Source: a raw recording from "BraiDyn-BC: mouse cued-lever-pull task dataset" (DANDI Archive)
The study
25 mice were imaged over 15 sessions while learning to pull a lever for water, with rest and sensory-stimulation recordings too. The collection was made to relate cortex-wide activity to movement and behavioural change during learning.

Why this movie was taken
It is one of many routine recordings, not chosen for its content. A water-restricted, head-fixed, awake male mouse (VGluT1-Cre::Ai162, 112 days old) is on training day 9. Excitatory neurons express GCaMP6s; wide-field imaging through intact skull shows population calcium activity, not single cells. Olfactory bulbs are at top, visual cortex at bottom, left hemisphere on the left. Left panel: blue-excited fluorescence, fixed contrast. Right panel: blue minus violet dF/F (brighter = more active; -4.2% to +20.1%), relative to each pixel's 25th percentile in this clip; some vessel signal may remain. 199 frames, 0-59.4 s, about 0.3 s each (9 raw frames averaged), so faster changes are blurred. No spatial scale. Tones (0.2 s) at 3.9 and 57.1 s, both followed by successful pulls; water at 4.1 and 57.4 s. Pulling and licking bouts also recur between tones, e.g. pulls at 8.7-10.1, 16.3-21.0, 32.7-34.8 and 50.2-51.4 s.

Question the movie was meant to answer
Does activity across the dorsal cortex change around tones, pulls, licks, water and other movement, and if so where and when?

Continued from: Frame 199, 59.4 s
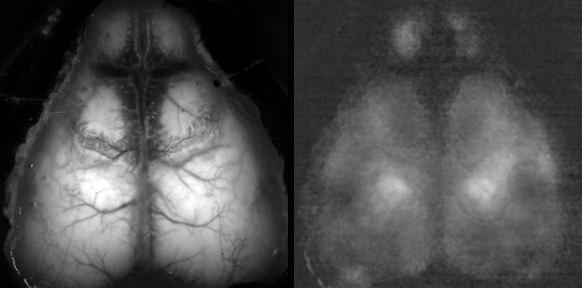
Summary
Dorsal cortical excitatory neurons in this awake mouse alternate between quiet and broad, mostly bilateral excitation, as movement, body feedback and arousal probably drive connected areas together. Bouts last seconds and recur throughout. Most lack a tone, but nearly all carry a logged pull and licking, and mean cortical signal follows the load sensor's body movement closely (r = 0.83 over 2 s bins). A venous flare accompanies the start of every logged lick bout, with anterolateral frontal and lateral somatosensory activity, while medial frontal areas remain gaps (27.9, 44.7 s). Paired parietal-somatosensory patches then often strengthen as the veins fade (4.5, 16.8, 45.3, 57.9-59.4 s), favouring firing over blood. The longest pull, 16.3-21.0 s, recruited retrosplenial and visual cortex almost together by 17.1 s, then kept a fluctuating high state that collapsed soon after its end. Frontal cortex often quietened first and posterior areas last (15.3, 52.2 s), but visual cortex was deeply suppressed at 44.1 and 56.4 s, so that order is not fixed. The bulbs partly followed cortex with a lag of 0.6-1.5 s, but also dipped on their own, probably with sniffing. The recording ends mid-response, with both parietal patches bright.

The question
Partly. Activity clearly changes around pulls: parietal-somatosensory patches rise at 9.0, 16.8, 33.6 and 51.0 s, and activity falls soon after pulls end (21.9, 36.0, 52.2 s). Both rewarded pulls evoke frontal-lateral and parietal responses (4.2-5.1, 57.3-59.4 s), but unrewarded pulls with licks evoke similar bouts (24.3-25.2, 30.9-31.5, 40.2-41.1, 44.7-45.3 s), so movement accounts for most of the pattern. Tone, lick, pull and water overlap within a few frames, and only two tones occurred, so their effects cannot be separated; no distinct auditory response appeared. Both cued responses rode on rises that began before the tone (3.3, 56.7 s). Licking and pulling usually start together; the 32.7 s pull is the clearest exception, with somatosensory-parietal activity first and frontal cortex joining when licking began at 33.9 s. Small changes also precede movement: lateral patches over probable whisker cortex (27.0, 39.6, 44.1 s) and retrosplenial strips (49.8, 56.7 s). Venous signal limits onset timing.

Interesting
1. The parietal patches are relative gaps at some bout onsets (27.9, 50.1 s) and fill later, but lead at others (9.0, 16.5 s). The gaps follow deep troughs there, so they may largely reflect a lower starting point. They may be hindlimb or trunk cortex receiving feedback. I am fairly sure of the pattern, unsure of the cause. Map them with the sensory-stimulation recordings and align them to body video.

2. Venous flares accompany all 16 logged lick bouts within about a frame (for example 3.3, 16.2, 24.3, 33.9, 44.7 s). Uncorrected fluorescence over the sinus rises there too, often by about 20%, so the veins probably lose blood rather than fill; in other mice large draining veins lose haemoglobin at locomotion onset (PMC11931294). At rest this mouse shows vein brightening in vigorous movement without licks, so effort rather than licking itself may be the cause. Compare the separate blue and violet channels, intracranial pressure and calcium-insensitive GFP mice.

3. The bulbs dip near many onsets and rebound, and their balance changes: right-brighter at 0 and 15.3 s, left-brighter at 59.4 s. Sniffing and unequal nasal airflow could explain this. I am moderately sure that bulbs and cortex can part company, but the airflow explanation is a guess. Record airflow at each nostril, then briefly block one.

